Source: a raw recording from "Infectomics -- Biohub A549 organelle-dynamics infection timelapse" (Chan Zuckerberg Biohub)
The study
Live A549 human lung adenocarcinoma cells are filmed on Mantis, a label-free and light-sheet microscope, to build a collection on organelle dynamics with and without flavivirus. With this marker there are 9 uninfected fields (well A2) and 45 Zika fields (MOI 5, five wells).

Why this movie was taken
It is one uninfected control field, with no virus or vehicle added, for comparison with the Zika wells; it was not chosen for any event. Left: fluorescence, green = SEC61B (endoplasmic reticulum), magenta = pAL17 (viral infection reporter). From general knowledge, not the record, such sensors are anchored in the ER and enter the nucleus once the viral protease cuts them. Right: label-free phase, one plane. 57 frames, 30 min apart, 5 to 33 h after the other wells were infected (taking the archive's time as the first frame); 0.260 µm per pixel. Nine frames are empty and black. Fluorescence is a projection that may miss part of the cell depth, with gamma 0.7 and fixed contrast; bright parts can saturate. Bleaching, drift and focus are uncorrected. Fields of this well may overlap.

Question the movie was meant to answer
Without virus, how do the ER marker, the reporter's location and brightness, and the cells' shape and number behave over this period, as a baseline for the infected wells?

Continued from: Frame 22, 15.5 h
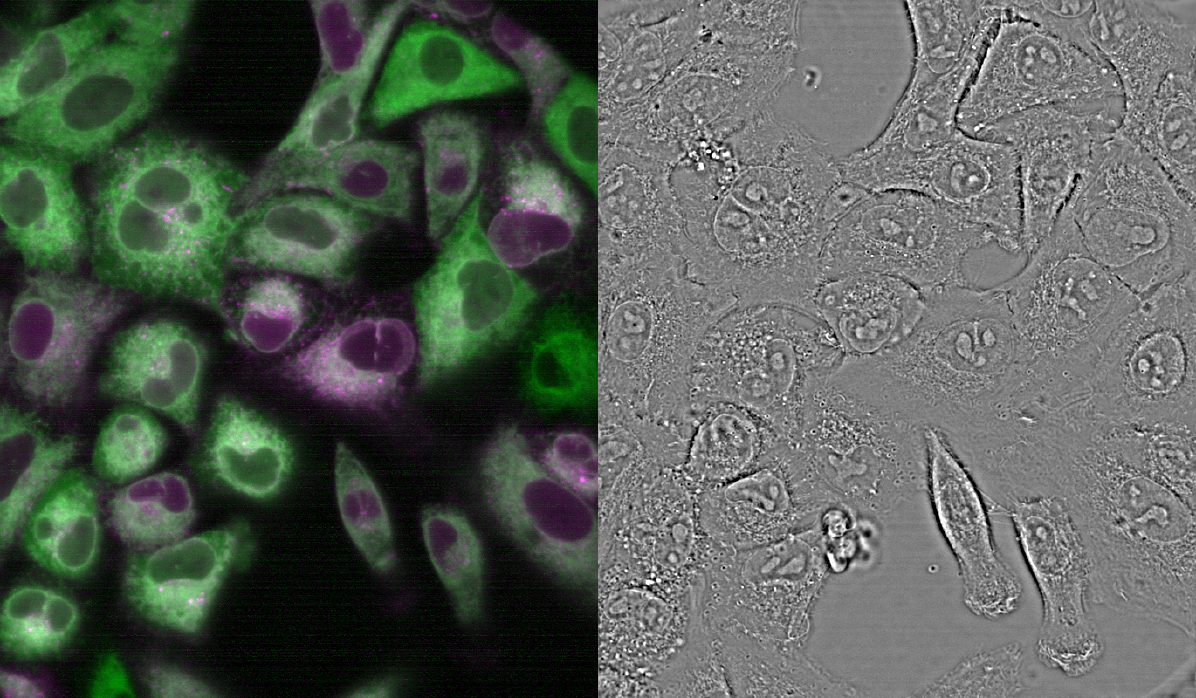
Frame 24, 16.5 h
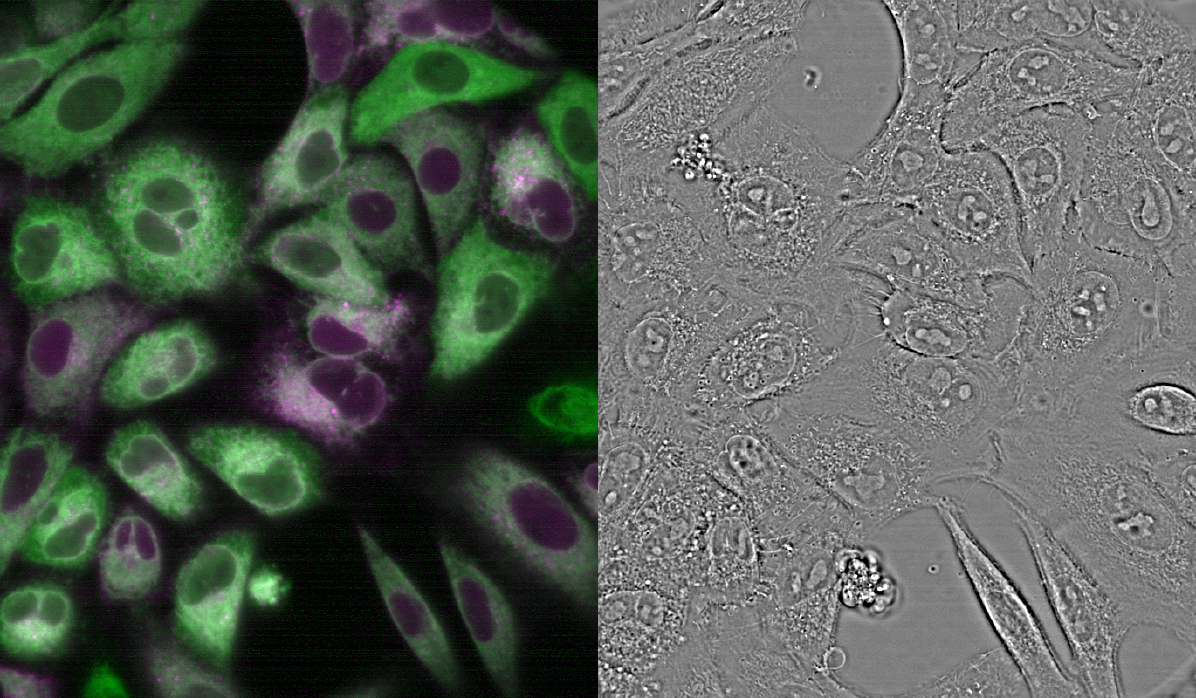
Contraction and respreading continue without a division, and the left-hand cell I suspected of early mitosis was only contracting: its nuclear clearing widened by 16.0 h, and by 16.5 h it lay elongated with a SEC61B-rimmed nucleus, still one cell.

The migrating daughters advance toward the lower edge as narrow spindles, their tails still anchored near the neighbours behind them, which probably keeps them under tension. A left-hand island cell stretched to meet those tails by 16.0 h, and cells in the right-hand island closed a small opening between them. The small pAL17-rich cell slid across its partner, leaving retraction fibres; both retain nuclear pAL17, and the partner's SEC61B-lined cleft persists, consistent with a folded or lobed envelope.

The SEC61B-bright cell at the right rounded, then became oval with its nucleus visible, so neither division nor death is evident.

The apoptotic body, still dim at 16.0 h, is strongly SEC61B-positive at 16.5 h. Its contents therefore persist ten hours after fragmentation, and no neighbour has visibly digested it.

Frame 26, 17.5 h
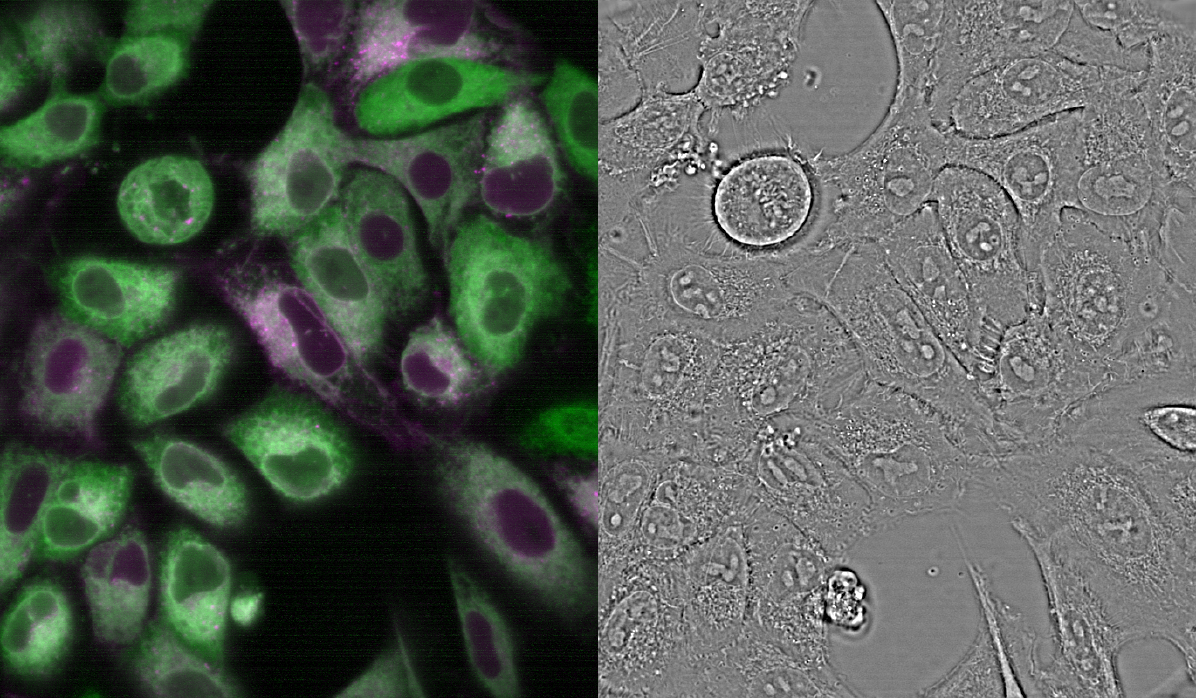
Two more cells have entered mitosis, including the binucleate one. Its nuclei became irregular around the shared bright mass by 17.0 h, while its edge drew in smoothly. By 17.5 h it is a sphere in which both nuclei and the small compartment have given way to one ragged SEC61B-poor clearing, with ER and pAL17 puncta around it. Both nuclear envelopes have probably broken down together, pooling two chromosome sets in one cytoplasm as expected in a binucleate cell; whether the spindle is bipolar or multipolar cannot be seen.

The large SEC61B-rich cell at the upper left went from spread to two compact, touching daughters within 30 min. By 17.5 h both are respreading with SEC61B-bounded nuclei.

The small pAL17-rich cell pulled away from its partner, leaving retraction fibres. The partner elongated, and its cleft became a SEC61B-lined crease along one pAL17-positive nucleus, favouring a folded envelope. One migrating daughter has moved largely beyond the lower edge, trailing its tail, a loss by migration rather than death.

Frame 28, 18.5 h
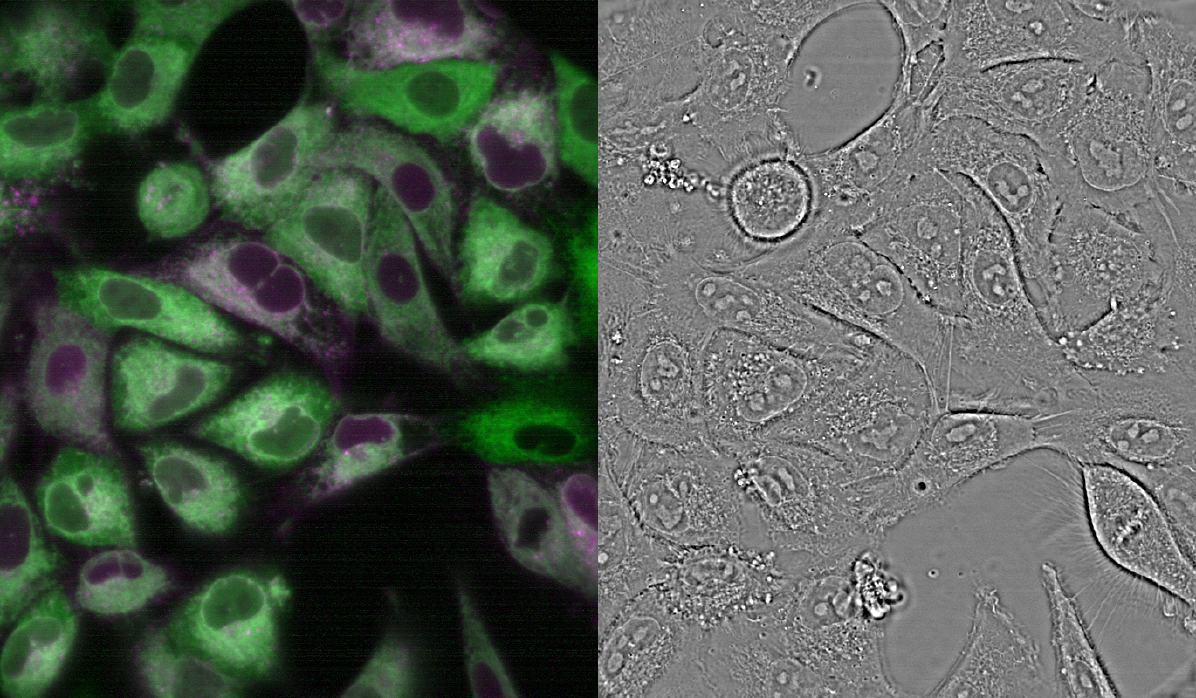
Mitosis continues without virus, but at different speeds. The large SEC61B-rich cell on the right went from spread to rounded around an ER-poor clearing by 18.0 h. By 18.5 h it was two separate, already flattening daughters; the lower has a large and a small SEC61B-rimmed nuclear profile, probably a lobed nucleus or micronucleus. Below it, the large pAL17-positive cell contracted onto retraction fibres within 30 min, lost its distinct nuclear pAL17 and shows a band of material in phase, probably a metaphase plate. It stays angular and attached.

The formerly binucleate cell remains one sphere after an hour and its profile has shrunk. Its clearing has nearly closed, so it may be delayed by an abnormal spindle, dividing along the optical axis, or failing; none is established.

The SEC61B-bright cell respread with visible nucleoli, arguing against death. The small pAL17-rich cell crawled down to meet it across the gap, while its partner's crease became a SEC61B-lined partition between two nuclear lobes, or possibly two nuclei.

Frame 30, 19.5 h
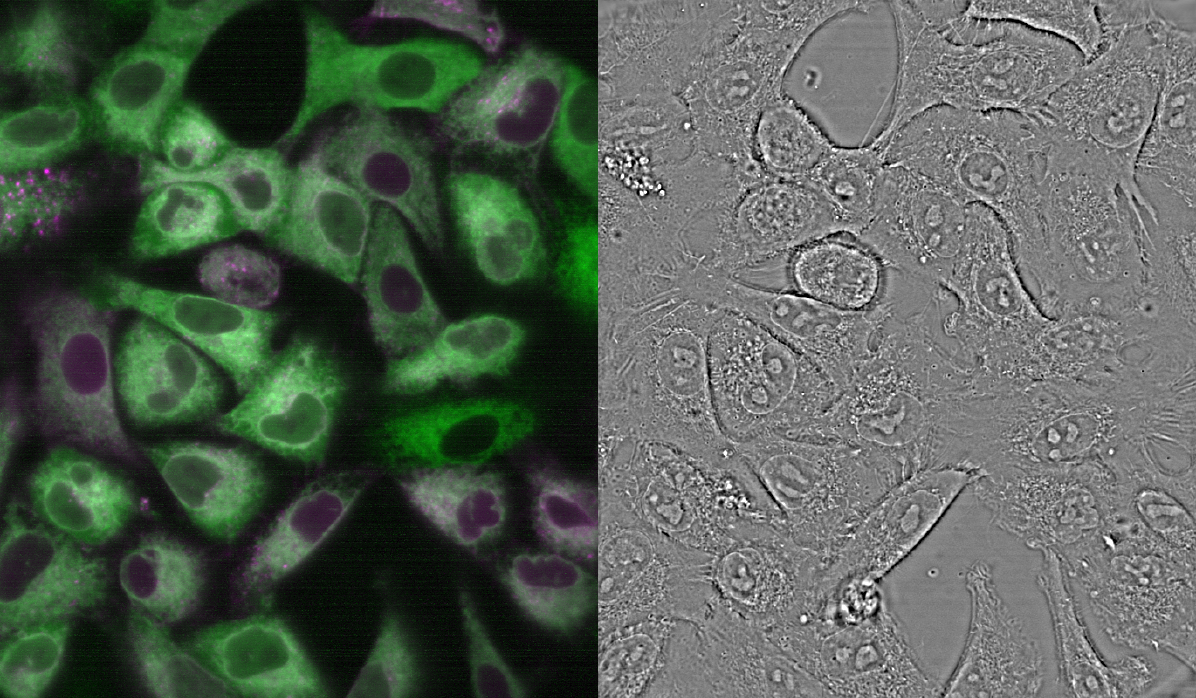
The formerly binucleate cell has completed cytokinesis, so its long rounding was not a failed division. Its sphere became two rounded daughters by 19.0 h, now flattening with reforming SEC61B-bounded nuclei. The lower nucleus is irregular and lobed, the upper small. Two daughters suggest a functionally bipolar outcome from the pooled chromosomes, though their ploidy cannot be read here. A neighbouring cell pushed a process between them.

The metaphase-like pAL17 cell divided faster: by 19.0 h two separate daughters already carried nuclear pAL17, and both are spread with lobed nuclei by 19.5 h. The level is low, about 0.4 of the cytoplasm at 19.0 h, compared with about 0.65 in the mother's nucleus at 17.5 h and 0.2 over the plate. A modest soluble pool refilling or being enclosed by the new envelope fits this; strong import does not.

The pAL17 cell with the partitioned nucleus drew in at 19.0 h with two distinct profiles, then rounded and lost them by 19.5 h. It is probably entering mitosis; puncta surround an irregular clearing.

In the right-hand lower daughter, the small nuclear profile is no longer separate, favouring a lobe over a micronucleus.

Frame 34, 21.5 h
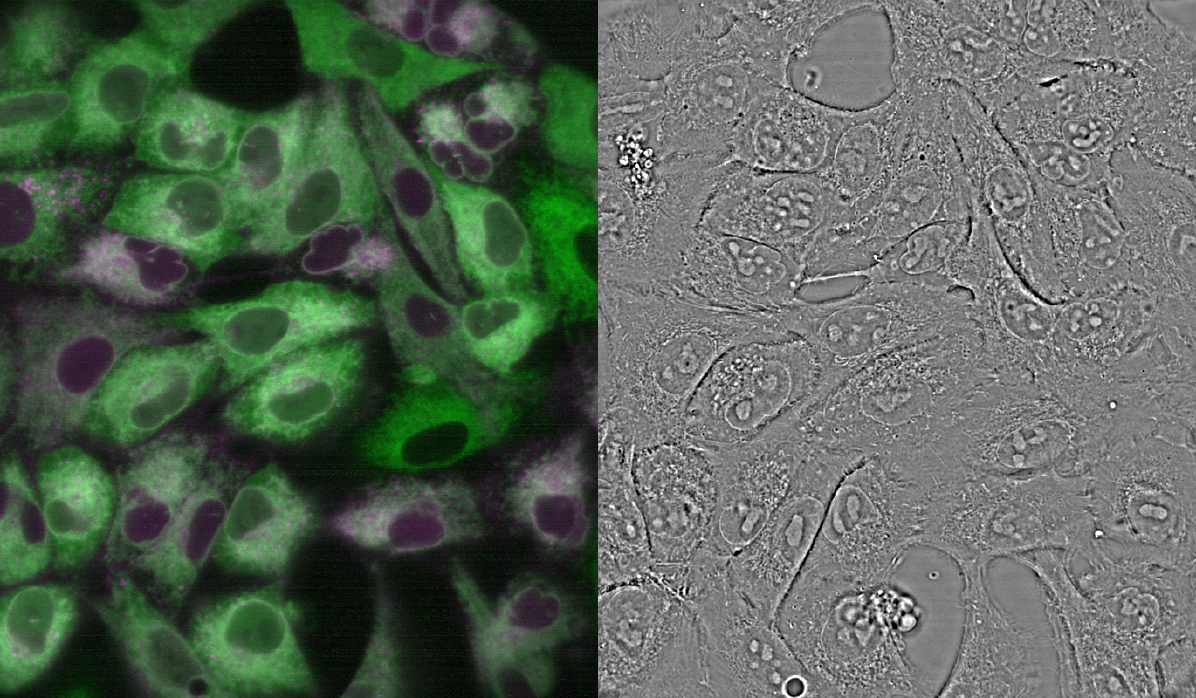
Two more pAL17 cells have become pairs in this uninfected field. The cell with the partitioned nucleus completed its suspected mitosis by 20.0 h, and its daughters' nuclei already held faint pAL17 again, well below the bright cytoplasm beside them. They spread apart with lobed nuclei facing each other and ER and puncta gathered on their outer sides. The upper-right cell drew in at 20.0 h and was two compact cells by 20.5 h; by 21.5 h they lie close together with strongly multilobed, pAL17-positive nuclei, though its metaphase fell between frames.

Such lobing can be transient. The lower daughter of the earlier metaphase-like pAL17 cell kept its lobes until about 20.5 h, then had a smooth nucleus by 21.0 h, probably as envelope expansion and chromatin decondensation filled the indentations. The formerly binucleate cell's daughters have spread with larger nuclei, the upper one curving around a juxtanuclear mass.

A pAL17 cell's thin tether across the lower gap was lost by 21.0 h, and the cell swung leftward, probably by contraction after adhesion failed.

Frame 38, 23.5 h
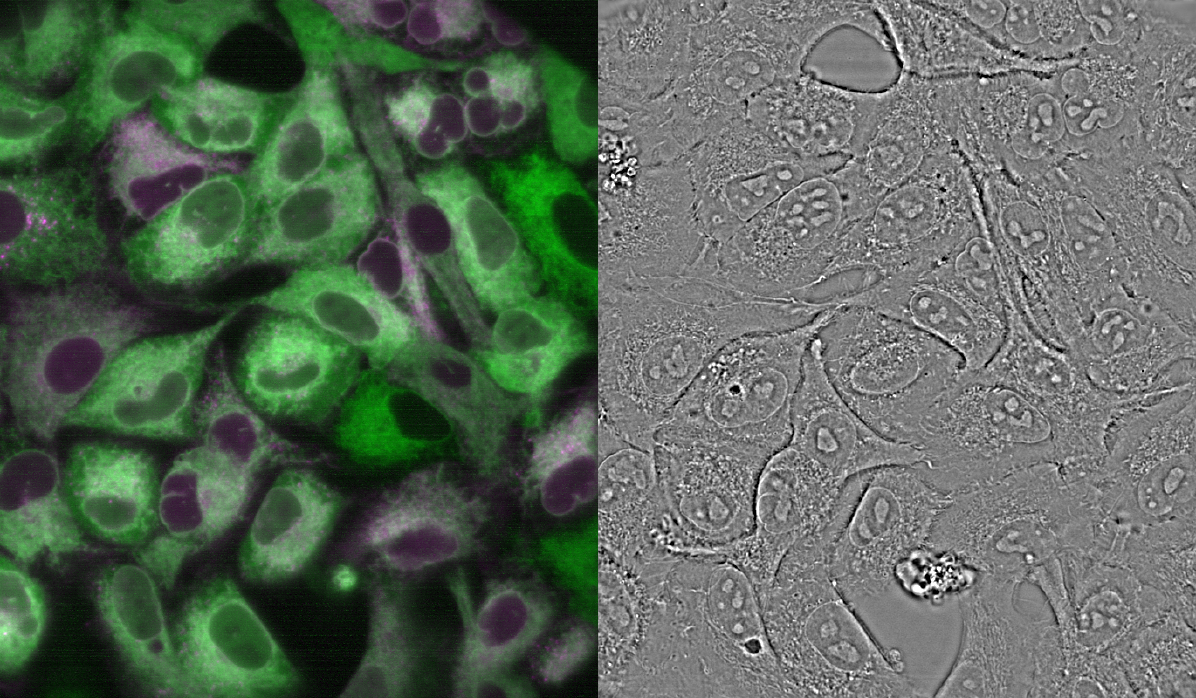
No division completes in these two hours. The field is crowding and rearranging, and faint nuclear pAL17 persists in the moving cells. The partitioned-nucleus cell's daughters part further: the left one climbed between SEC61B-rich neighbours by 23.5 h, its lobed nucleus drawn out, while the right one sent a thin process down alongside the spindle-shaped cell from 23.0 h. Probably they are squeezing through narrow spaces, with the nuclei deforming.

In the lower pAL17 pair, one nucleus moved up into a cleft as neighbours drew back. Its partner keeps a SEC61B-lined crease throughout, so folding here is not just brief post-mitotic lobing. The upper-right daughters likewise still have multilobed nuclei, now with rounded, nearly separate profiles, making missegregation or micronuclei more plausible.

A large SEC61B-rich cell in the centre of the left-hand group rounded by 23.0 h with its curved nucleus intact: contraction, not mitosis. The formerly binucleate cell's upper daughter stays spread above it, its nucleus still lobed around the juxtanuclear mass. Cells narrow the upper gap. The apoptotic body, still a granular, SEC61B-positive clump, slid off a cell into the lower gap, favouring surface attachment.

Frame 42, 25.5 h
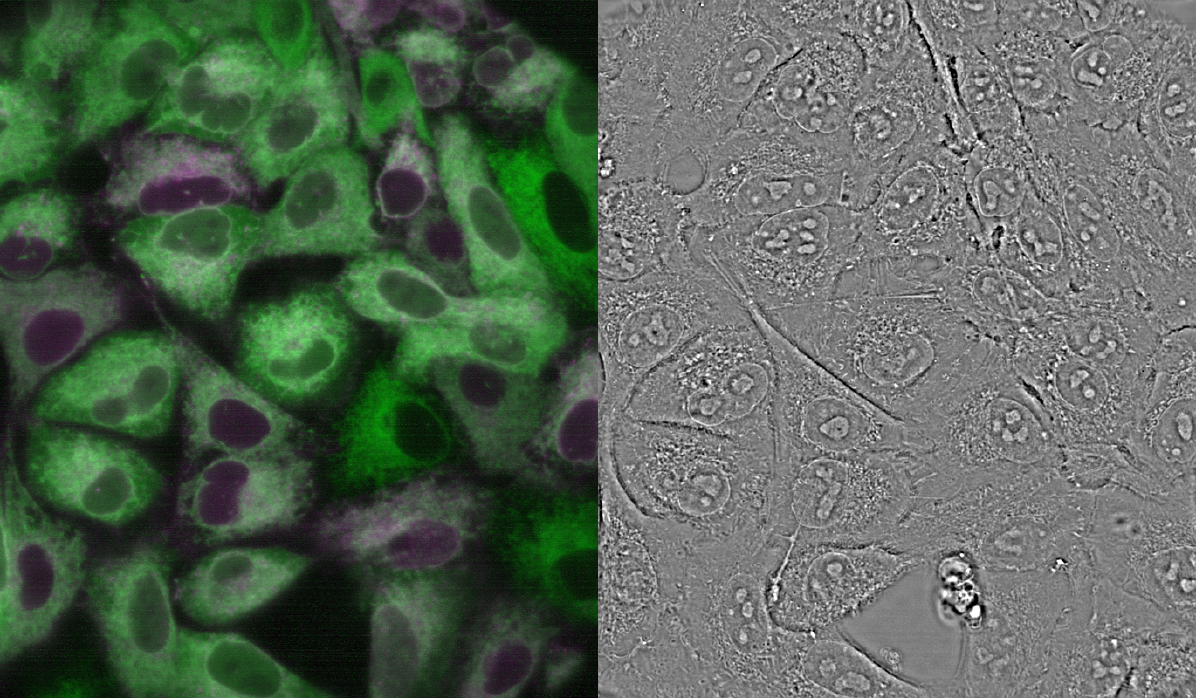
Division has resumed in the uninfected field, and spreading cells have closed the upper gap. The cell bordering that gap was spread at 23.5 h and had become two refractile spheres by 24.0 h, most likely daughters just past mitosis. By 25.5 h both have flattened as separate SEC61B-rich cells, one settling between neighbours to the right, so its displacement helped fill the layer.

The upper left-margin cell with pAL17 puncta probably divided as well. Its large nucleus at 23.5 h gave way by 24.0 h to a ragged SEC61B-poor clearing as the edge drew in on retraction fibres. It was blebbing and compact at 24.5 h, and by 25.0 h a smaller cell with a folded, faintly pAL17-positive nucleus respread there. A sister may lie beyond the border, so division is likely but not proven.

Nuclear shape is also reversible. The partitioned-nucleus cell's right daughter withdrew its process by 25.0 h, and its lobed nucleus looks smooth by 25.5 h, probably as confinement eased. In the lower pAL17 pair, the upper cell stretched through the cleft toward the left-hand island, while its partner's crease shallowed and then deepened again. A SEC61B-rich neighbour's curved nucleus became two near-separate profiles without mitotic rounding, suggesting deep lobing.

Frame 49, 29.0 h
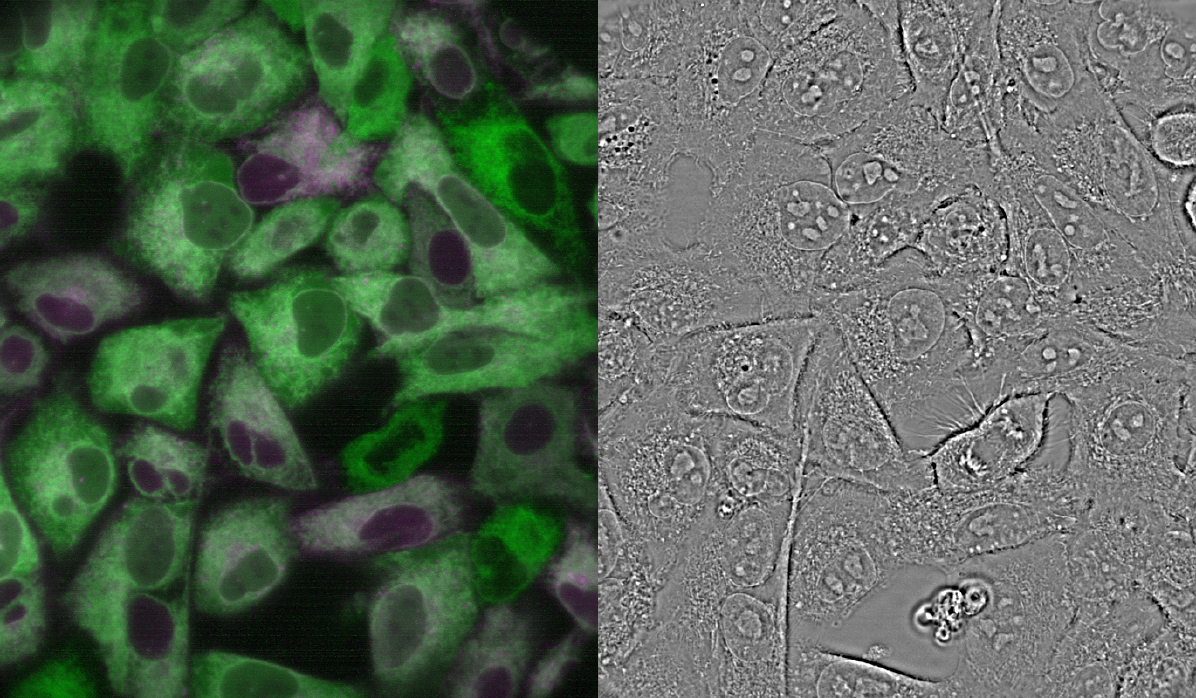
Division has accelerated again without virus. A lower-left margin cell with nuclear pAL17 rounded by 26.0 h and was two spheres by 26.5 h. One small daughter probably moved in between the SEC61B-rich cells, and its pAL17-positive nucleus has two deep lobes. A spread upper-central cell rounded at 27.5 h and was two small cells by 28.0 h, now flattening with SEC61B-bounded nuclei. A cell in the lower-right corner was a sphere at 27.0 h and two by 27.5 h. The left-hand pAL17 cell drew in at 28.5 h, and by 29.0 h two cells with faint nuclear pAL17 occupy its place, probably daughters. Two round profiles at the right margin are another pair, whose mother rounded at 28.5 h.

The central SEC61B-bright cell had an indented nucleus at 28.5 h. It has now contracted onto retraction fibres, with band-like material inside an elongated ER-poor clearing, suggesting metaphase or early anaphase.

The lower pAL17 pair slid past each other and separated; the partner's crease persists as deep lobes. By contrast, the large SEC61B-rich cell that had contracted around a curved nucleus gained a smooth, broad nucleus by 28.0 h without dividing, so its deformation was reversible.

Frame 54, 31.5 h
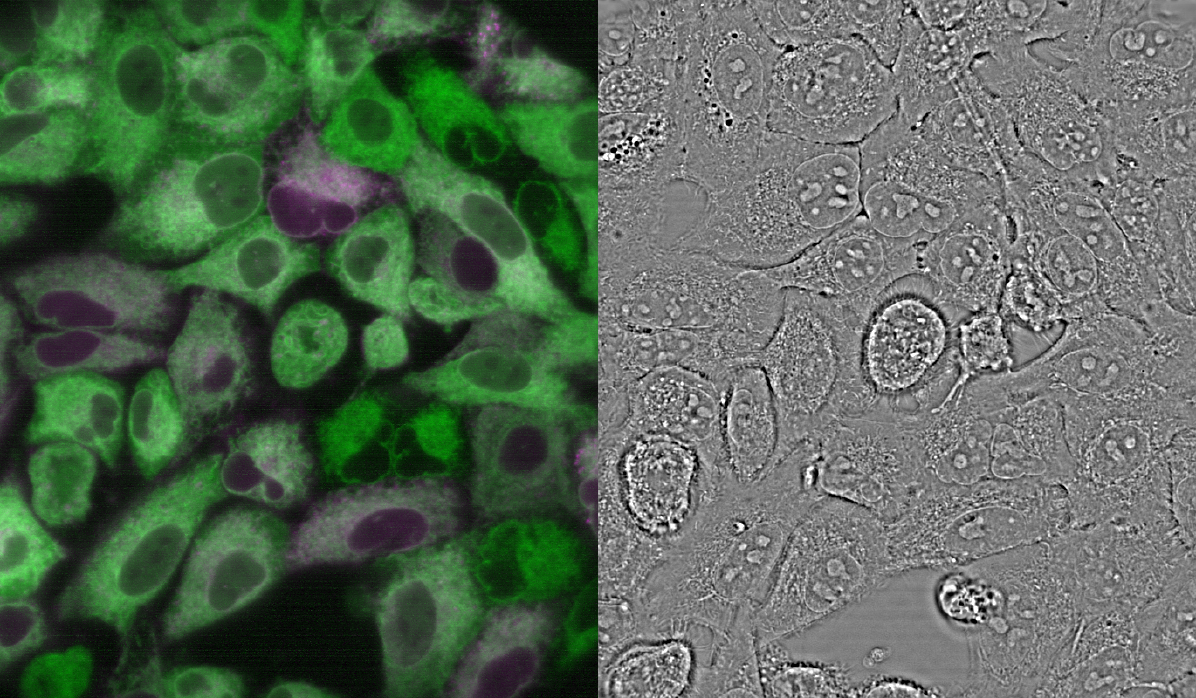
Mitosis continues at a high rate without virus. The central SEC61B-bright cell's suspected metaphase is confirmed: by 29.5 h it was two daughters, and their SEC61B-rimmed nuclei still look lobed and face each other two hours later. A left-hand cell went from spread to a sphere by 30.0 h, two daughters by 30.5 h and flattening cells by 31.0 h. The SEC61B-bright cell at upper right contracted onto retraction fibres by 30.5 h and was two cells by 31.0 h; a lower-edge cell rounded for at least 30 min before becoming two.

The large central cell, spread at 31.0 h, is now a sphere with a ragged ER-poor clearing, probably in early mitosis; the large lower-left cell looks similar. Next to the central cell, a neighbour with an intact nucleus at 31.0 h is replaced by two small, irregular, blebbing bodies without clear nuclei: either very recent daughters or apoptotic fragmentation.

The pAL17-rich upper cell's nucleus became lobed by 29.5 h without rounding, as a SEC61B-bright neighbour pushed across it, suggesting mechanical deformation.

